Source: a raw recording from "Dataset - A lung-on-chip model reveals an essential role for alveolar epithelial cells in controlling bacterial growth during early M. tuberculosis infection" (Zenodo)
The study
The authors infect a lung-on-chip model containing alveolar epithelial cells with Mycobacterium tuberculosis and extract bacterial fluorescence intensity over time from image stacks to measure growth rates.

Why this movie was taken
It is one of many time-lapse recordings collected for growth measurements, not chosen for what it shows. Strain, treatment, host species, infected cell type and time since infection are not recorded. Left: transmitted light, one plane (14 of 14 throughout); small fixed rings, if seen, are probably membrane pores. Right: maximum projection of 14 planes, 5 µm apart; green is inferred to be fluorescent bacteria (single rods unresolved, halo is out-of-focus light), magenta an unknown second label. 0.216 µm per pixel. Two acquisitions are joined: frames 1-3 (0-9 h), a gap of unknown length, then frames 4-8 (another 18 h), with steps inferred to be 4.5 h. Focus, position and brightness can jump at the join. In frames 1-3 the green object is at the end of the stack and may look too dim or blurred. Fluorescence is smoothed and background-subtracted; contrast is fixed over time; green gamma is 0.75.

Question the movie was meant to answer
Does the green signal at this site change in intensity or extent over time, and how, within each acquisition?

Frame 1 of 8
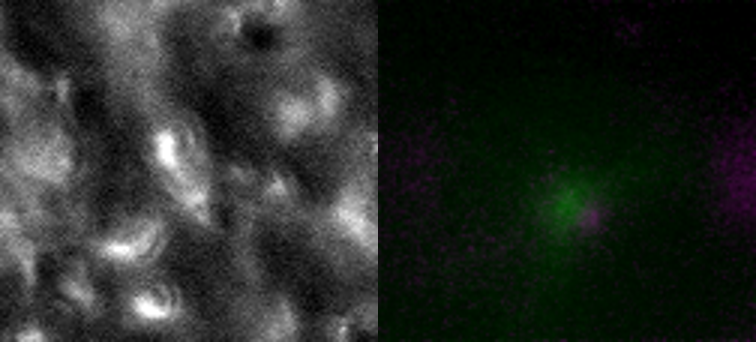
The system is a lung-on-chip infected with *Mycobacterium tuberculosis*, whose bacteria carry a fluorescent reporter. Alveolar epithelial cells form the lining; such models often also include macrophages and an endothelial layer, but the host cells here are not identified. In other work, inhaled bacilli are mostly taken up by macrophages, where they can block phagosome maturation and multiply, while alveolar epithelium can also harbour them and its surfactant can restrain growth. The bacterium divides slowly, roughly once a day in rich culture, so 9 h could bring only a modest rise in signal even during healthy growth. The experiment uses total fluorescence as a proxy for bacterial mass, asking whether this site grows, holds steady or declines.

At the start, one small bacterial focus is present, weak and diffuse, overlying the tapered end of a spindle-shaped cell about 25 µm long. Rounder, refractile cells roughly 10–15 µm across lie nearby, and could be macrophages or loosely attached epithelial cells. The overlap suggests, but cannot prove, that the bacteria are inside the spindle cell, since the projection merges depths. A spot of the unknown second label adjoins the focus. Because the focus lies at the end of the stack, its dimness does not establish a low bacterial load.

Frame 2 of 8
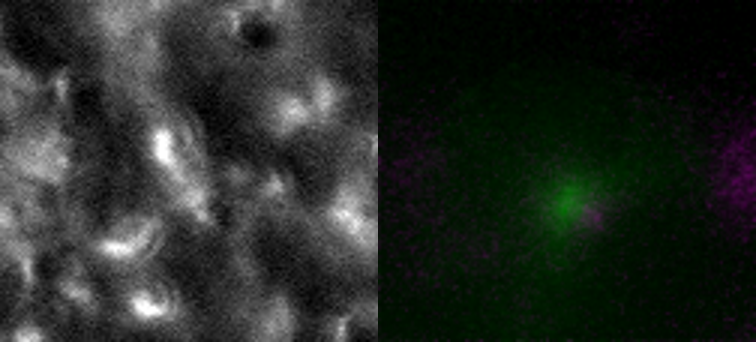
The bacterial focus gives a stronger reporter signal after about 4.5 h: its core rises by roughly a quarter and the faint halo by about a fifth, while it stays over the tapered end of the spindle cell. Doubling once a day would add only about 15% in this time, so either these bacteria multiply faster than that or something else contributes. The core looks slightly sharper, so a small change in focus may add to it. A move of several micrometres into the imaged volume is less likely, because that should shrink the out-of-focus halo, whose dim edge stays about 32 µm from the cluster. More reporter per bacterium is also possible, and one step cannot separate these.

The bacteria have not visibly dispersed or seeded a second site, and the spot of the second label beside them does not brighten with them. The spindle cell and its rounder neighbours hold their positions and outlines, with only slight changes in refractile texture, so the host cells are nearly stationary and show no rounding, blebbing or detachment. That stability fits a cluster held in or on one cell, but still does not prove it is intracellular.

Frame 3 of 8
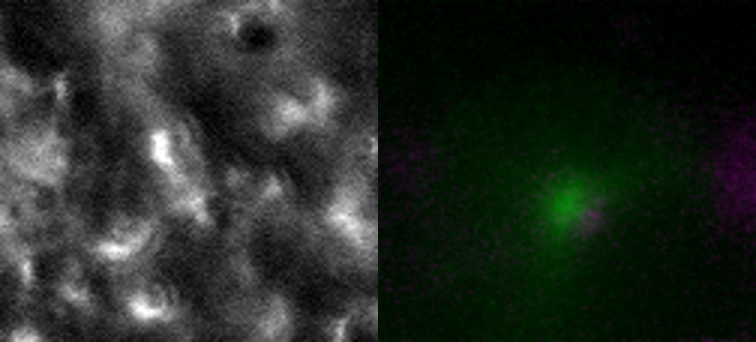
The bacterial focus gains reporter signal again, by nearly 30% in this step, so the core is now about 1.6 times as bright as 9 h earlier and the surrounding halo about 1.5 times. Daily doubling would give only about 1.3 times, so if light tracks bacterial mass the cluster is multiplying faster, with a doubling time nearer 13 h. Such rates are known: intracellular populations in macrophages can double in under 16 h (PMC13522540). Drift into the imaged depth explains the trend poorly, because core and halo brighten together while the halo's edge stays where it was. More reporter per bacterium could still contribute, so growth is the likely cause but not a measured one.

The bacteria remain as one focus at the tapered end of the spindle cell, with the second-label spot still beside it at much the same strength and no satellite focus. The spindle cell stays in place and keeps its elongated shape. The neighbouring rounder cell's curved rim is a little less distinct, probably from a small change in cell height or focus. The host cells therefore show no clear damage or migration while the bacterial signal rises.

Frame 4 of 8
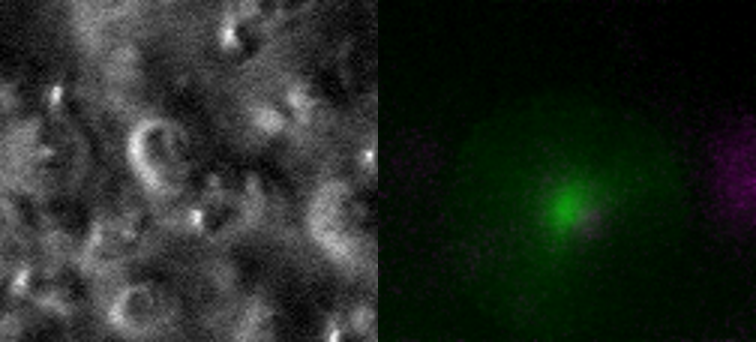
The bacteria persist as a single compact focus across the break of unknown length, still beside the second-label spot, so the site has neither been cleared nor visibly dispersed. The core is somewhat brighter and narrower, while the broad, round-edged halo has shrunk from about 64 to 52 µm across. Because this halo is out-of-focus light whose width depends on the distance to the farthest imaged plane, its shrinking means the stack now sits differently, not that bacteria withdrew. No growth rate can be read from this step; this frame is the baseline for the second acquisition.

The host layer looks different: where the spindle cell lay, a curved rim now encloses an oval about 12 by 16 µm, and the bacteria lie just beyond its lower edge, within a few micrometres of a small refractile granule. Most host outlines are also displaced by about 5 µm in the same direction, whereas the bacteria and second-label spot barely move. A new focal height under slanted illumination would do this to the whole layer, so it is likelier than one cell rounding or being replaced. The earlier overlap with a "spindle cell" may therefore have been partly focus-dependent, weakening it as evidence for a particular host cell.

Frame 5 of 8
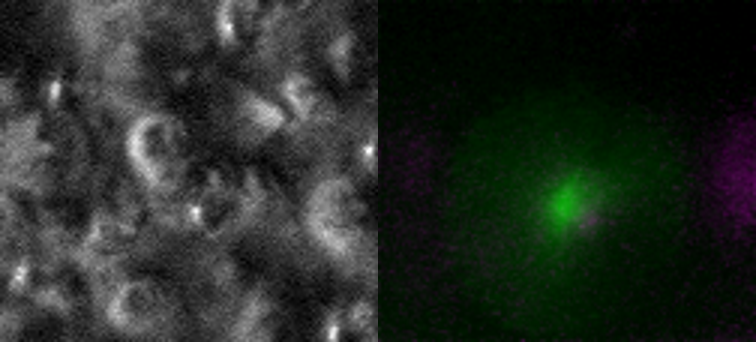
The bacterial cluster gains about a quarter in reporter signal over this first 4.5 h step of the second acquisition, in its core and in the surrounding halo alike, so it emits more light overall rather than simply coming into better focus. No join falls in this interval, so the rise can be compared directly, and accumulation of bacteria within the cluster is the simplest reading. It is not clean evidence, because the second-label spot and the broad patches of that label also brighten in this step; a change in exposure or staining shared by both channels could supply part of it. More reporter per bacterium is possible too.

The cluster stays in place beside the second-label spot, and a short tapered extension now shows at one end of its long axis. It could be bacteria extending from the mass or an edge brought into focus. No satellite focus appears.

The oval host profile beside the bacteria keeps its rim. Farther away, two adjoining refractile bodies have sharpened along the cleft between them, and another has become visible nearby, probably through small movements or height changes. Some host cells therefore remodel locally, without clear disruption next to the bacteria.

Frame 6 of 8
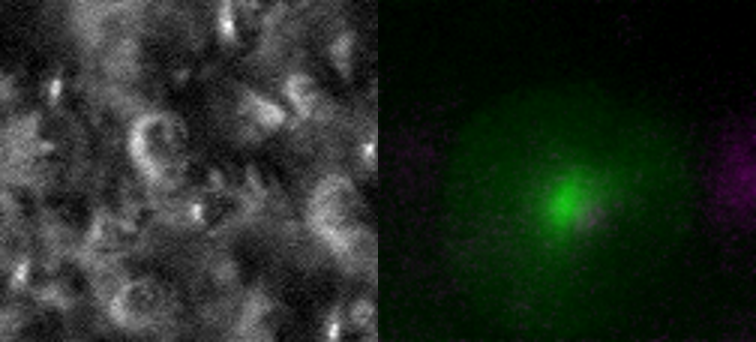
The bacterial cluster continues to gain reporter signal, with two successive rises now seen in the second acquisition. Core and out-of-focus halo each brighten by about a fifth at the same site, and the halo keeps nearly the same width. A cluster merely coming into sharper focus should concentrate its light rather than brighten core and halo together, so this favours greater total emission. That is most simply explained by bacterial accumulation, although more reporter per bacterium remains possible. The tapered extension is blunter and less distinct, so it may depend on focus. No second focus appears, so any new bacteria are staying in the cluster.

The second label goes the other way: the spot beside the bacteria and the patches farther away each lose roughly 15%, giving back much of their previous gain. This rise in the bacterial channel is therefore not a brightening shared by both channels. The oval host profile and nearby refractile granule persist; a distant refractile cell narrows, probably by a small shape or height change. The host layer shows no disruption near the bacteria that would indicate cell death.

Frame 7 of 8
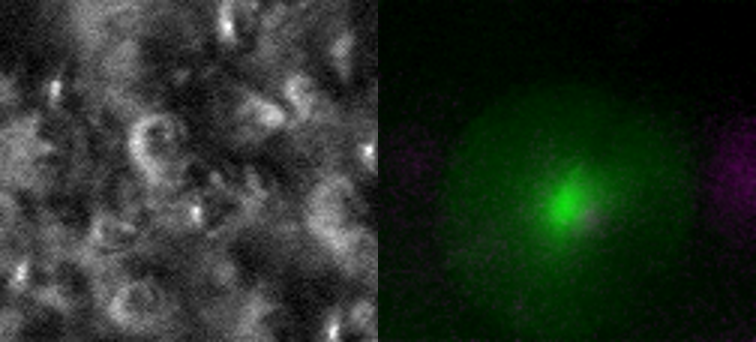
The bacterial cluster gains reporter signal for a third successive step in this acquisition, by about a quarter in both its core and the surrounding halo, so total emission is still rising. Its core is now about 1.85 times as bright as at frame 4, 13.5 h ago, against about 1.5 times for daily doubling. If emission tracks bacterial mass, the cluster is doubling in about 14–15 h, close to the pace suggested in the first acquisition. More reporter per bacterium would make growth look faster than it is.

The cluster again shows a short, tapered projection a few micrometres long, at the same end of its long axis and about as far from the centre as when it was first seen at frame 5. *M. tuberculosis* forms cohesive, aligned cords in alveolar epithelial cells and macrophages on lung-chips (PMC10642369), so this could be a bundle of bacteria leaving the mass. Its fading and return without lengthening suits an edge passing in and out of focus at least as well. No separate focus has formed.

The oval host profile shows slightly more internal detail and a distant refractile pair looks a little rounder, while the layer beside the bacteria stays in place without visible disruption. The growing signal therefore still has no obvious host response.

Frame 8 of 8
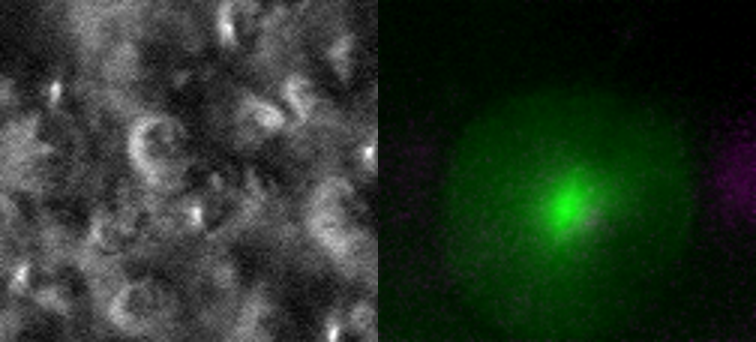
The bacterial cluster keeps gaining reporter signal through the last interval, its fourth successive rise in this acquisition. The core brightens by a further quarter and the halo by nearly a third while the halo's outer edge stays put, so total emission is still increasing with no sign of a plateau or decline. Over these 18 h the core has become about 2.3 times as bright and the total signal about 2.5 times, against 1.7 times for daily doubling. The bacteria would therefore have a doubling time of about 13–15 h if light tracks their mass; rising reporter content per bacterium would make the true one longer.

The cluster has filled out without changing shape. Its bright core is about a fifth larger than at frame 4 in both length and width, roughly 12 by 8 µm, and keeps the same mild elongation of about 1.4 to 1. The tapered projection has not lengthened and its tip is less distinct as the mass around it brightens, which weakens the case for an extending cord. No second focus has formed.

The second-label spot persists without brightening, and the patch of that label farther away changes little. The host layer is almost unchanged, so the bacteria appear to accumulate locally without visible host damage or clearance. Whether they are inside a cell remains unresolved.

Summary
In this lung-on-chip, *M. tuberculosis* grows among host cells that could contain it, shelter it or be damaged by it. Reporter fluorescence stands in for bacterial mass, although reporter content per bacterium and focus also affect it. Over the first 9 h (frames 1–3), one compact bacterial focus became about 1.6 times as bright without founding a second site. It persisted across the unrecorded gap, so it was neither cleared nor visibly dispersed. Over the next 18 h (frames 4–8), its signal rose by about 20–30% at each 4.5 h step, reaching 2.3 times its starting brightness in the core and about 2.5 times in total. Core and surrounding out-of-focus light rose together at every step, and the core filled out by about a fifth while keeping its mildly elongated shape. Multiplication within a cohesive cluster is the simplest explanation. Nearby host cells made only small shape or height changes within each acquisition, with no clear rounding, detachment or loss beside the bacteria. The host profile changed across the gap, but the focal height changed as well, so that is not firm evidence of a host response. Whether the bacteria are intracellular remains unknown.

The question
Yes: intensity rises in both acquisitions, while extent changes little. In the first, the focus lies at the end of the stack, but core and halo brighten together and the halo's edge does not move, so drift into the imaged depth is unlikely to explain most of the rise. In the second, four successive rises show no plateau or decline. The first of these (frames 4–5) coincides with a brightening of the second label; in the later steps that label falls or holds steady. If light tracks bacterial mass, both acquisitions imply a doubling time of about 13–15 h. That is faster than the 18–24 h usual for bulk populations but within the range reported inside macrophages, where some double in under 16 h (PMC13522540). It is an estimate from displayed projections, and more reporter per bacterium would inflate it. Three other sites from the same dataset brightened 2.2- to 2.7-fold over the same frames, so this site is not unusual, though a change in reporter or illumination shared by all sites is not excluded. The halo, about 52–55 µm across in the second acquisition, does not measure bacterial spread. The step from frame 3 to frame 4 cannot be used.

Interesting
1. The second-label spot stays beside the bacteria throughout without rising along with them, so it is not leakage of the bacterial signal. In the second acquisition it lies roughly over a small rounded profile, with a refractile granule within a few micrometres of the bacterial core. This could be an infected cell, a dying cell or debris, or chance overlap in depth; a membrane pore could also make the profile. Confidence is high for persistence, low for identity. Identify the label, then use confocal sections with membrane and viability dyes.

2. The second label brightens from frame 4 to frame 5, then its distant patch loses about 18% by frame 6 and changes little afterwards, while the bacteria keep brightening. The swing resembles that label's other step-to-step variation, so staining, exposure or cell movement could explain it; steady bleaching fits poorly. Confidence in a lasting fade is low. Compare uninfected sites and different exposure schedules.

3. The cluster grows brighter without seeding satellites, and a tapered projection shows at one end in frames 5 and 7 but is indistinct in frames 6 and 8, without lengthening. This could reflect a cord, which *M. tuberculosis* forms in lung-chip epithelial cells and macrophages (PMC10642369), confinement by a host cell, or an edge passing through focus. Confidence is low. High-resolution three-dimensional imaging, with cording-deficient bacteria for comparison, would separate these.

